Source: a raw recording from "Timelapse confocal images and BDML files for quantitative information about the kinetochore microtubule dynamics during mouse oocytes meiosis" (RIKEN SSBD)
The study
The authors image live mouse oocytes in meiosis I to study how Aurora B/C kinase and PP2A-B56 phosphatase regulate kinetochore-microtubule attachment.

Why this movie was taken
It is one of a series of oocytes filmed to follow kinetochores and chromosomes in an experiment with the Aurora B/C inhibitor AZD1152. The archive labels every oocyte as treated, but controls may be included, so this oocyte's treatment is unconfirmed; dose and time of addition are unknown. Green: mEGFP-CENP-C (kinetochores). Red: H2B-mCherry (chromosomes). Microtubules are not labelled. Each of the 181 frames is a maximum projection of 17 planes 1 µm apart, so depth is lost. The field is about 30 µm wide (0.059 µm per pixel), not the whole oocyte. The frame interval and real times are unknown. Six segments were joined and the file order reversed so that the movie should play forwards (inferred). The field was probably re-centred during imaging: sudden whole-field shifts are probably not chromosome movement, and chromosomes can leave the imaged volume. Contrast is fixed, with no registration or bleaching correction; faint speckle is noise.

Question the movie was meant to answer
How do the positions and arrangement of kinetochores and chromosomes change over time in this oocyte?

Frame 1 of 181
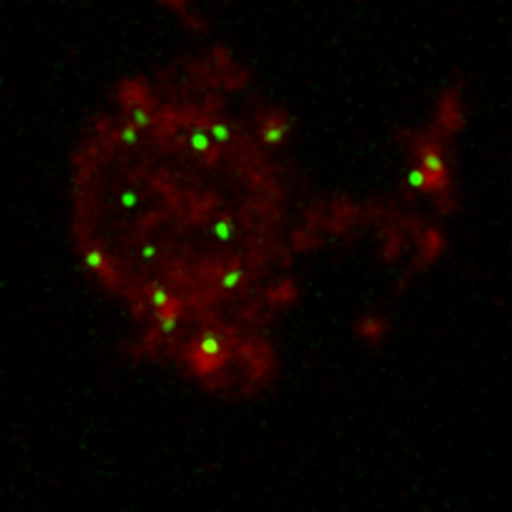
This mouse oocyte carries 20 bivalents, each a pair of homologous chromosomes joined by crossovers. In meiosis I the two sister kinetochores of each homologue act together, so a bivalent has two functional kinetochores that must attach to opposite spindle poles. CENP-C marks these sites on the inner kinetochore, and H2B marks the chromatin. From other work, Aurora B/C destabilises incorrect microtubule attachments by phosphorylating outer kinetochore proteins, while PP2A-B56 opposes it and lets attachments stabilise. Inhibiting Aurora B/C with AZD1152 tests that balance, although this oocyte's treatment is unconfirmed.

The oocyte appears still to be in prophase arrest, or just leaving it, with its chromosomes not yet individualised. Its chromatin is diffuse and forms a rounded shell about 12 µm across, probably wrapped around the nucleolus, with strands reaching into the surrounding nucleoplasm. The nuclear envelope is unlabelled, so its integrity cannot be judged. About 15 CENP-C foci are scattered over the shell and on an outlying strand, several beside denser chromatin that is probably pericentromeric heterochromatin. That is far fewer than the 40 sister-kinetochore pairs expected, probably because centromeres are clustered, with some overlapping in projection or outside the volume. The kinetochores show no alignment or consistent pairing that would suggest a spindle is acting on them.

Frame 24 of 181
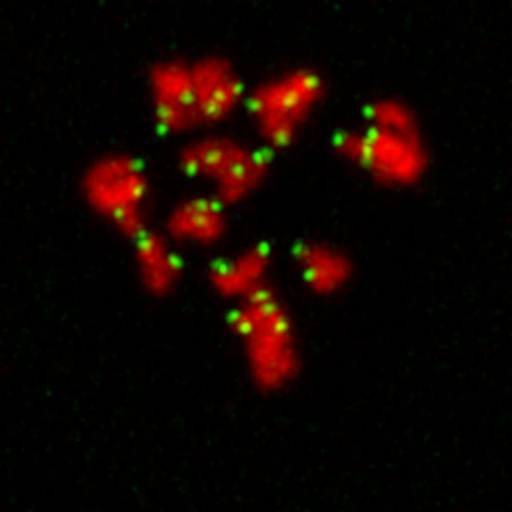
The oocyte has resumed meiosis and reached early prometaphase. CDK1 activation and condensin loading probably drive this, though neither is visible here. The perinucleolar shell first shrank slightly, to about 11 µm, then collapsed between frames 9 and 13, presumably as the nucleolus disassembled around nuclear envelope breakdown. The chromatin then packed into denser, brighter bodies, an irregular clump that had loosened into about ten separated masses by frame 24. Several still hold more than one bivalent.

CENP-C foci rose from about 15 to nearly 40, close to the number expected. Clustered centromeres have therefore come apart, supporting the earlier interpretation, although a more compact set also fits better within the imaged volume.

Many outer bivalents now point their kinetochores inward and their arms outward. In other mouse oocyte studies, chromosomes spread this way around a young microtubule ball, so microtubules may be pushing the arms out. No common axis or plate exists, so stable biorientation is unlikely yet.

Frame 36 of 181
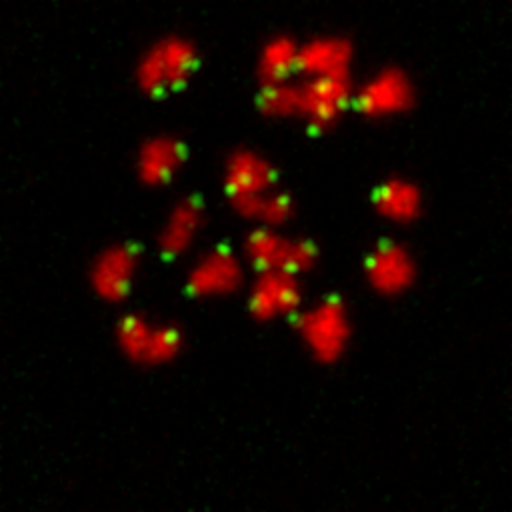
The bivalents have largely individualised but are still in prometaphase without a shared axis. The ten or so masses have resolved into about 13 bodies, most now a single bivalent with two CENP-C foci. The lower column came apart first, by frame 28, whereas a group of about four bivalents at one edge remains tangled. The kinetochores' greatest spread grew from about 16 to 19 µm, mostly by frame 32, so the bivalents separated by spreading apart as well as by rearranging.

Peripheral bivalents still turn kinetochores inward and arms outward, several around a chromatin-poor gap. This strengthens the microtubule-ball interpretation: kinetochores probably contact its surface laterally while arms are pushed away. Inner bivalents may lie above or below the ball in projection.

One slender bivalent now has kinetochores at opposite ends, about 3.7 µm apart, perhaps an early sign of bipolar pulling, or simply its orientation. Another, at the periphery, has its pair nearly touching, so tension is not general. Attachments are probably immature; this stage reveals nothing about AZD1152.

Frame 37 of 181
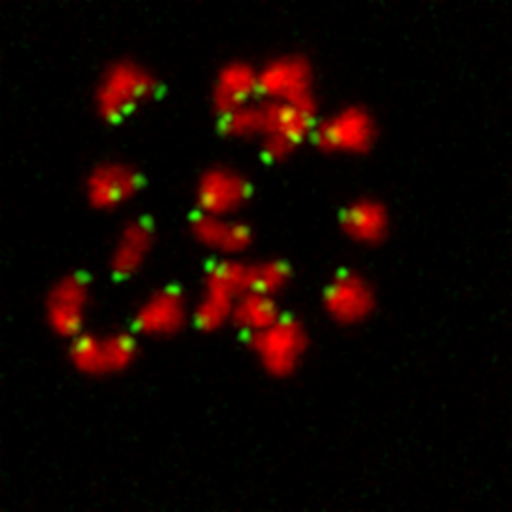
The oocyte remains in prometaphase: individual bivalents shift locally, but no common spindle axis emerges. All of them are displaced by roughly 3 µm in nearly the same direction, probably from re-centring or drift, while the set still spans about 19 µm.

Against that common shift, neighbours move by about 1 µm or less. Two overlapping central bivalents draw apart, so their pairs of CENP-C foci are now easier to assign, and the cluster below them rearranges. At the lower edge, a U-shaped bivalent moves inward, bringing its kinetochores within about 1.3 µm of those of its two neighbours. Microtubules probably drive this jostling through lateral contacts, although rotation in projection could contribute.

The slender bivalent keeps its kinetochores about 3.6 µm apart, so it shows no further stretching. One outer pair separates from about 0.5 to 1.1 µm, which tilting could explain. Most outer kinetochores still face inward, so stable biorientation of the set remains unlikely.

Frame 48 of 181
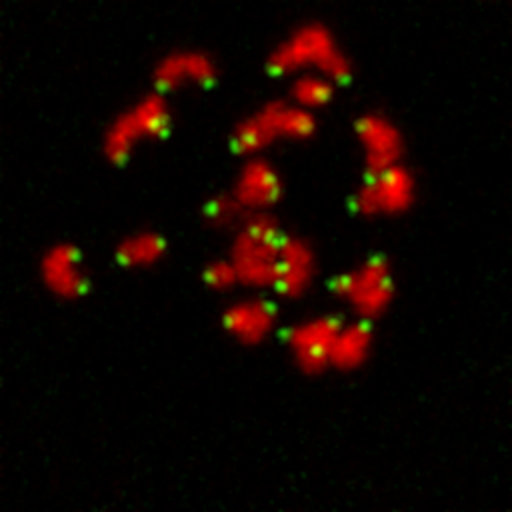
The bivalents are sorting into an open ring, probably as microtubules carry them over the surface of an expanding spindle or microtubule ball. The last tangled group comes apart by about frame 44: one bivalent moves to the outside, another arches below it, and a third swings to the neighbouring side. Together with the lower bivalents and central cluster, they now border a chromatin-free gap about 5 by 7 µm. Most kinetochores along this border face the gap, with chiasmate arms outward. Several bivalents have opened into V or C shapes, the widest with its CENP-C foci about 4 µm apart, so homologous kinetochores may be held at separate sites on the microtubule surface.

In other mouse oocyte studies, such a ring becomes a prometaphase belt around the spindle equator. Here it is incomplete, with several outliers and a crowded centre. The slender bivalent's kinetochores are now only about 2.4 µm apart, which weakens the case for sustained bipolar pulling, though tilt could contribute.

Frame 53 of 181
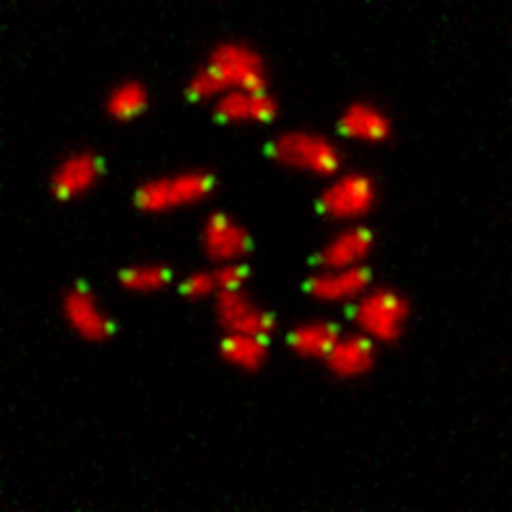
The bivalents are changing from folded shapes toward straighter rods, suggesting that some homologous kinetochores are now pulled in opposite directions as the spindle gains polarity. In the column beyond the gap, two neighbours lie nearly parallel, their CENP-C foci at opposite ends and about 3.4 µm apart. A similarly oriented rod on the other side spans about 4 µm. This is the first hint of a shared axis, but several bivalents tilt differently and there is no plate, so stable biorientation is unproven. Rotation in projection could also straighten them.

The crowded centre has partly cleared. Around frames 50 to 51 two of its bivalents move several micrometres toward the far column, and by frame 53 both have joined it. Microtubules probably carry them, perhaps over or under the spindle, so the gap is no fixed barrier. Nearly 19 bodies are now distinguishable, yet the set still spans about 20 µm. One upper bivalent instead joins the top group, and the slender bivalent remains near 2.4 µm, so progress is uneven.

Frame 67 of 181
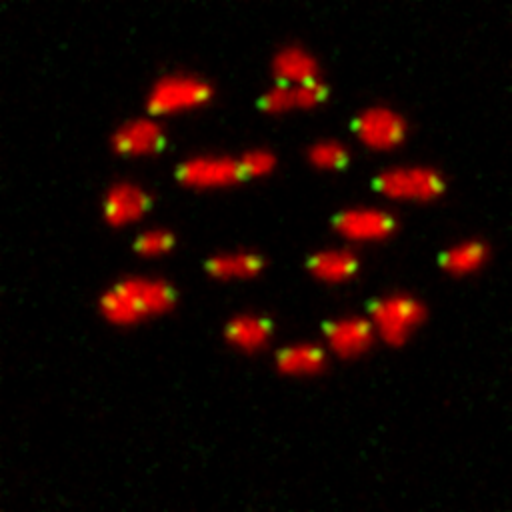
The spindle now appears bipolar: most bivalents have turned onto one shared axis, with CENP-C foci at opposite ends 2.5 to 3.7 µm apart. The hint at frame 53 thus becomes a general pattern, clear by about frame 60. Near frame 65 most of the set tilts together and then swings back, suggesting that the spindle turns as a unit. Orientation precedes congression, because bivalents remain spread over about 22 µm along this axis, with no plate or clear equatorial belt. Several lower ones still turn both kinetochores inward, so biorientation is incomplete.

One small upper bivalent apparently comes apart. At frame 62 its two lobes, each with an outer kinetochore focus, are barely joined; by frame 67 they are nearly 2 µm apart, their kinetochores about 5.7 µm apart. Opposing pull probably separated homologues held by a weak or lost chiasma, though a chromatin thread too faint to detect could remain. Counting them as one pair gives the expected 20. This single event cannot be attributed to AZD1152.

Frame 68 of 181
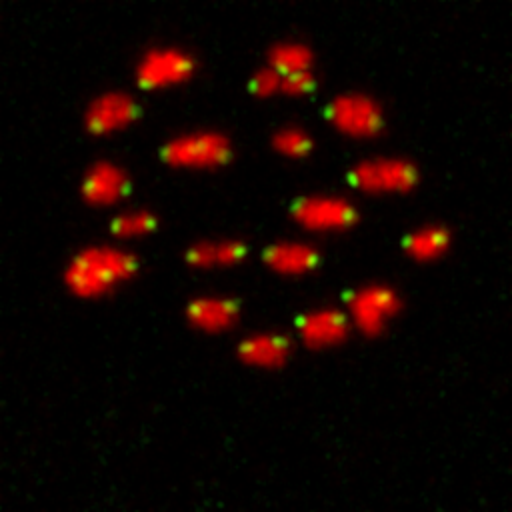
The spindle stays bipolar and keeps its orientation, while the homologues of the small upper bivalent continue to part. One of them moves about 1 µm relative to the set, in the direction its kinetochore faces, and now overlaps a long neighbouring bivalent, where a third CENP-C focus probably marks its kinetochore. On that assignment, the partners' kinetochores go from about 5.7 to 6.2 µm apart, with no chromatin visible between them. Linkage may be lost, but the pair still lies along the spindle axis. In aged mouse oocytes, overstretched homologues with no detectable H2B between them could still be functionally connected while they kept that alignment (PMC4507009), so a fine thread cannot be excluded.

All the chromosomes also shift by roughly 2 µm, probably from re-centring or drift. Within that shift, two inner bivalents move nearly 1 µm toward the centre of the set, halving one gap to about 1.7 µm. Yet the set still spans about 22 µm along the spindle axis, so this is local movement rather than general congression. A slender central bivalent stretches slightly, from about 2.5 to 2.8 µm, with a dimmer waist, perhaps under tension, although tilt or noise could explain it. Lower bivalents still turn kinetochores inward.

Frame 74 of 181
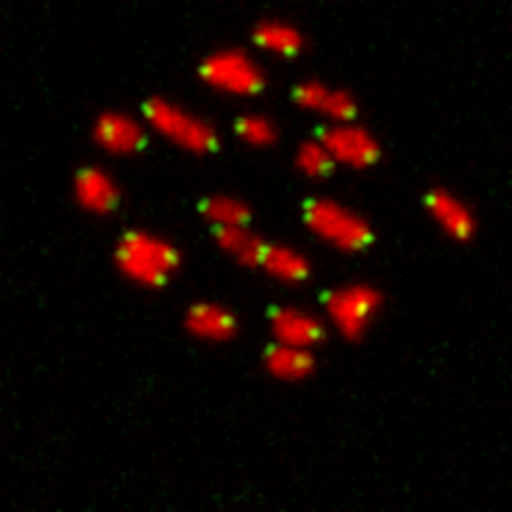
The bipolar spindle turns, and individual bivalents begin to congress. The shared kinetochore axis tilts by about 30°, mostly by frame 72, and holds that tilt, probably through spindle rotation. Within the set, a small bivalent leaves one side column and travels about 5 µm to the central group, while another comes in from the opposite side and overlaps a central bivalent. Both keep kinetochores at opposite ends, as expected if microtubules move them while bioriented. Meanwhile a long bivalent moves outward, so the set still spans about 22 µm without a plate. Lower bivalents tilt toward the common axis, but several still carry chromatin outward.

The parting homologues keep changing their spacing. One emerges from beside the long bivalent, supporting the earlier kinetochore assignment. Their kinetochores reach nearly 9 µm apart by frame 69, then return to about 5.5 µm, still facing opposite ways and roughly along the spindle axis. Polar ejection or changing attachments could push them back, and so could recoil of an undetected thread. A dumbbell-shaped bivalent nearby narrows at its waist but stays joined.

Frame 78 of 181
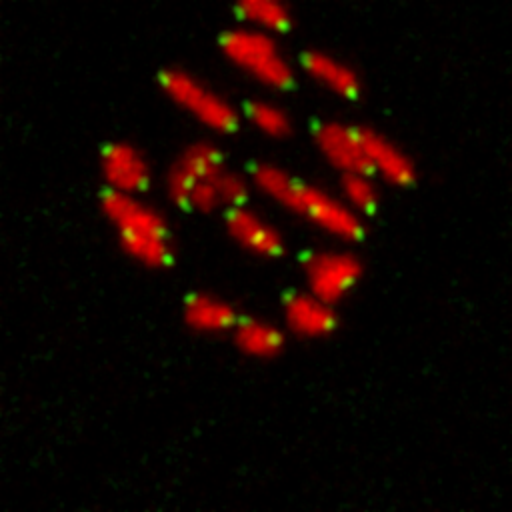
The bipolar spindle is gathering bivalents toward its middle. Kinetochores now span about 17 µm along its axis, down from about 21 µm, although there is still no metaphase plate. The distant bivalent accounts for much of this, travelling about 5 µm inward along the axis, mostly after frame 76. Its kinetochores stay at opposite ends and move apart from about 2.6 to 4 µm, suggesting that it congressed while bioriented and under tension, though tilt may contribute.

A second bivalent takes a different route from the opposite edge. It briefly turns both kinetochores inward, bends into a C, then joins the crowded centre. Lateral transport or temporary attachment toward one pole could explain this; microtubules are needed to decide.

Lower bivalents now align better with the common axis, and two overlapping central ones slide past each other along it. Meanwhile the parting homologues' kinetochores separate again, from about 5.5 to 9.3 µm, still facing opposite ways. That is about twice the spacing in the longest joined bivalents, with no chromatin visible between them. Yet the pair stays close to the spindle axis, so this could be either two univalents facing opposite poles or one overstretched bivalent. It cannot be attributed to AZD1152.

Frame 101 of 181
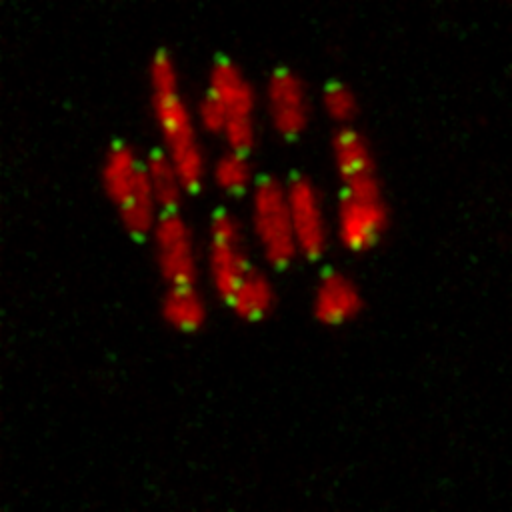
The bivalents now share one axis almost completely, but they are still not gathered at an equator. That axis turns by about 40° in the same direction as the earlier tilt, mostly before frame 89, then stays nearly steady. The bivalents turn together, so the whole spindle is probably rotating, though oocyte movement could contribute.

The lower bivalents rejoin the main group one by one; only one still lies clearly apart. Their CENP-C foci now sit at opposite ends, and the crowded C-shaped group has opened into rods, so biorientation is probably close to complete in projection. Many long bivalents keep kinetochores 4.5 to 5.5 µm apart, farther than at frame 67, consistent with stronger pulling. Yet kinetochores still span about 17 µm along the axis in staggered tiers, so net congression has stalled while bivalents exchange places.

The likely univalents still face opposite ways, about 9 µm apart at frame 93 and 6 µm now, although crowding makes their identity uncertain. The dumbbell-shaped bivalent may also be parting, but overlap prevents a firm call.

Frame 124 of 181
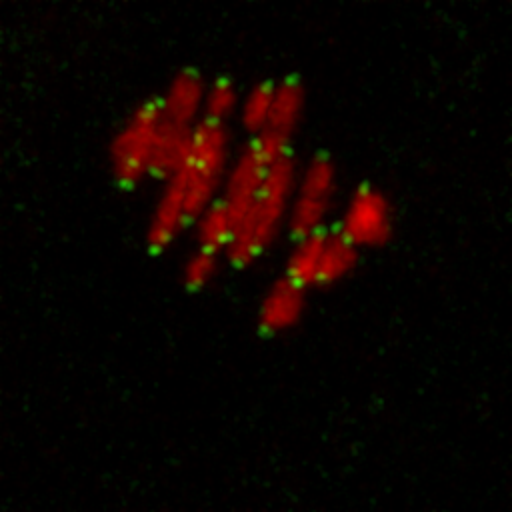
The bipolar spindle keeps turning and packs the bivalents closer together, but they still form no metaphase plate. Their shared axis rotates by about 30°, mostly by frame 120, with the set turning as a unit. The stray bivalent first drifts poleward, leaving a gap of about 5 µm, then returns roughly 3 µm relative to its neighbours between frames 109 and 113. It stays oriented along the axis, so it probably congressed while bioriented.

Kinetochores span about 18 µm along the axis while the stray is farthest out, near frame 109, then about 13 to 16 µm, and about 14 µm now. Long bivalents still hold theirs about 5 µm apart, consistent with sustained tension, yet staggered tiers and several lower bivalents show that equatorial positioning remains incomplete.

Two small lobes with opposite-facing kinetochores touch near frame 105, then show a clear gap at frames 109 and 113, their kinetochores reaching about 5.5 µm apart. They may be the earlier univalents or the parting dumbbell. Most other bivalents remain joined, so this is not general anaphase.

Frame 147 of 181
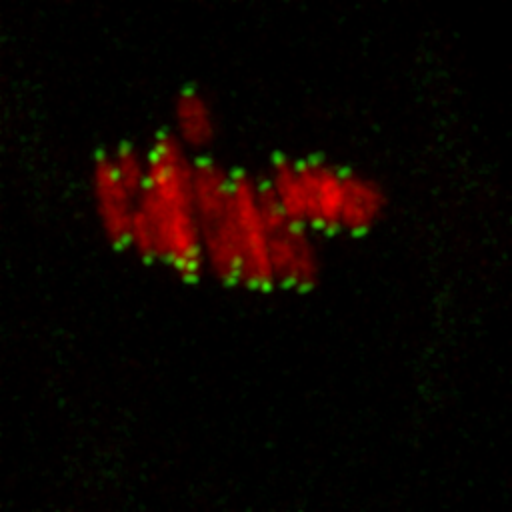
The spindle has brought nearly all its bivalents to the equator, forming the first recognisable metaphase plate. The kinetochores' spread along the axis had already fallen from about 14 to 12 µm by frame 128 and then changed little. Congression stays uneven: near frame 135 a lower bivalent lies apart poleward, then rejoins its neighbours by frame 139. What changes between frames 143 and 147 is mainly order, as the staggered tiers resolve into two rows of roughly 18 CENP-C foci facing opposite poles. About half the foci lay between the rows before; fewer than a quarter do now. Apart from one outlier, kinetochores span about 11 µm along the axis. Balanced poleward pulling and polar ejection of arms probably drive this. The axis also turns about 35°, mostly after frame 139, so a changed viewing angle may sharpen the plate.

The plate remains stepped, with the compact group at one edge sitting nearer one pole. Chromatin still bridges the two rows, so this is not anaphase. The outlier is a small chromosome with one visible kinetochore, facing the pole 3 to 4 µm beyond its neighbours. It is probably one of the suspected univalents, which would lack a partner's opposing pull, though its identity was not tracked continuously.

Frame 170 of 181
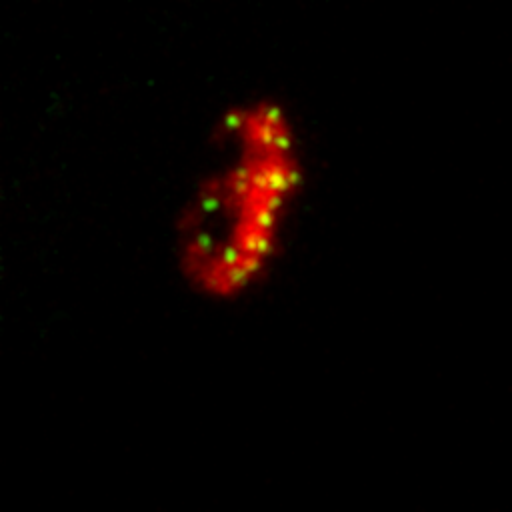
The oocyte has completed anaphase I, and one set of homologues remains in the field. Before it, the plate turns roughly 30° and long bivalents stretch to about 8 µm. Two small chromosomes at opposite faces of the plate leave it together between frames 153 and 154. Their kinetochores face opposite poles, about 22 µm apart at first and 27 µm at frame 155, while the other homologues remain joined. They could be univalents released by falling polar ejection, or one pair whose last weak link gave way just as anaphase began.

The other homologues part in a single interval, between frames 155 and 156. Both sets move with kinetochores leading and arms trailing, a few small chromosomes running ahead. The sets' kinetochores are about 10 µm apart at frame 156 and at least 20 µm at frame 157, and one set has left the field by frame 159. Probably the APC/C activated separase, cleaving arm cohesin while shugoshin-PP2A protected centromeric cohesion. About 20 CENP-C foci or close pairs fit half the chromosomes, but overlap prevents an exact count.

The retained set compacts, shows a broad disc at frame 166, and narrows to a curved band about 12 µm long, probably by turning. It lies near the cell edge, and from frame 160 faint cytoplasmic signal remains mainly on the side it came from, so it is more likely polar-body than egg chromatin. Successful division does not settle AZD1152 treatment.

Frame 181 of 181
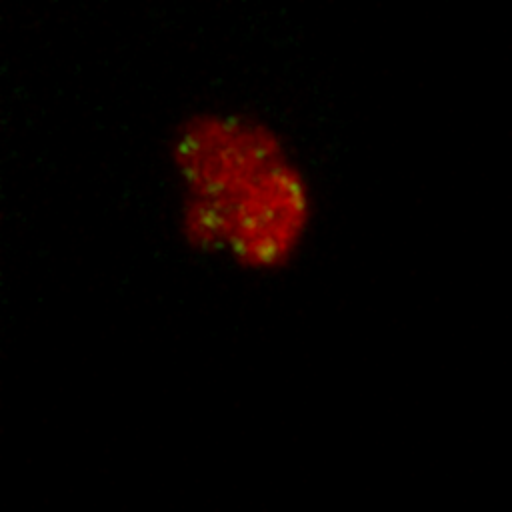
The retained set of homologues keeps turning without forming a lasting plate, and both its labels fade at the very end. Its long axis swings by roughly 60 to 90° between successive views, to the last frames. Several orientations recur: frame 174 resembles frame 170, and frames 175 and 178 resemble frame 172. This is probably reversible turning of a curved set, or imperfect frame order where segments were joined. In several of these views CENP-C foci still line the convex edge, a polarity retained from anaphase.

The set appears as a broad lobed mass in frames 176, 177, 179 and 181 but as a narrow crescent in frame 178, so the broad shape is partly a matter of view. H2B stays bright until frame 178, then falls by about a quarter and becomes more even by frame 181. CENP-C foci lose more than half their brightness over the same frames, leaving about 12 to 15 dim ones scattered through a mass roughly 8 by 9 µm. Falling CDK1 activity could cause decondensation, plausibly in a polar body, where chromosomes need not enter meiosis II. Because both labels dim within a few frames, greater depth could equally explain it, whereas bleaching would be slower. The movie therefore shows homologue separation but no stable metaphase II plate, and cannot settle AZD1152 treatment.

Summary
In meiosis I, microtubules must attach homologous kinetochores to opposite poles while chiasmata hold each bivalent together and allow tension to build. In frame 1, chromatin surrounds a probable nucleolus, with about 15 CENP-C foci. The shell collapses around frames 9–13, and by frame 24 nearly 40 foci mark condensing bivalents. These individualise and spread by frame 36 and form an incomplete ring by frame 48, most border kinetochores facing the gap, probably arranged on a microtubule ball.

Most bivalents share one axis by about frame 60, implying a bipolar spindle, but congression lags. They stretch, exchange places and turn together, remaining staggered at frame 124. The set is compact along the axis by about frame 128, but a recognisable, though stepped, plate appears only by frame 147. One small pair apparently separates by frame 67, and two small chromosomes leave the plate at frame 154, whereas the other homologues part between frames 155 and 156. The retained set, probably in the polar body, compacts and keeps changing orientation, and its labels fade by frame 181. Microtubules were not imaged, so their roles are inferred.

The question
The movie answers this partly. It clearly shows the sequence of arrangements: clustered centromeres on a chromatin shell (frame 1), individual bivalents (24–36), an incomplete inward-facing ring (48), a shared kinetochore axis without a plate (60–124), a late plate (147) and homologue separation (155–156). Apparent biorientation therefore largely precedes alignment in this oocyte.

Exact paths and distances remain uncertain because depth is lost, chromosomes overlap, the field shifts and one anaphase set leaves it. Rates cannot be given without a frame interval, and the joined, reversed segments make temporal order partly inferred. Attachment quality and any effect of AZD1152 cannot be judged from one oocyte of unconfirmed treatment.

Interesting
1. One small bivalent shows no chromatin between its homologues by frame 67, long before anaphase, and two small chromosomes leave the plate two frames before the rest. A weak chiasma or early cohesin loss could explain this. Bivalent separation into univalents precedes many errors in aged mouse oocytes, but there overstretched pairs without visible H2B could still be connected (PMC4507009). I am fairly confident of the gap, less of complete unlinking, and not of cause or continuous identity. Chromosome-specific labels, three-dimensional tracking and staining for crossovers and cohesin would test it.

2. Bivalents align with the spindle axis by frame 60, yet remain staggered at 124. Imbalanced pulling, weak polar ejection or unstable attachments could delay congression. I am confident of the projected order, but a second oocyte of the series, also of unconfirmed treatment, likewise aligns its bivalents before its plate tightens, so the delay need not be abnormal. Timed controls, labelled microtubules, cold-stable attachment assays and AZD1152 washout would help.

3. The retained set lies near the cell edge, with cytoplasmic signal mainly on the side it came from, so it is probably polar-body chromatin. Both labels fade after frame 178. I have low confidence in decondensation, because orientation or depth could mimic it. Membrane, lamin and CDK1-activity reporters, imaged across the whole oocyte, would settle both points.

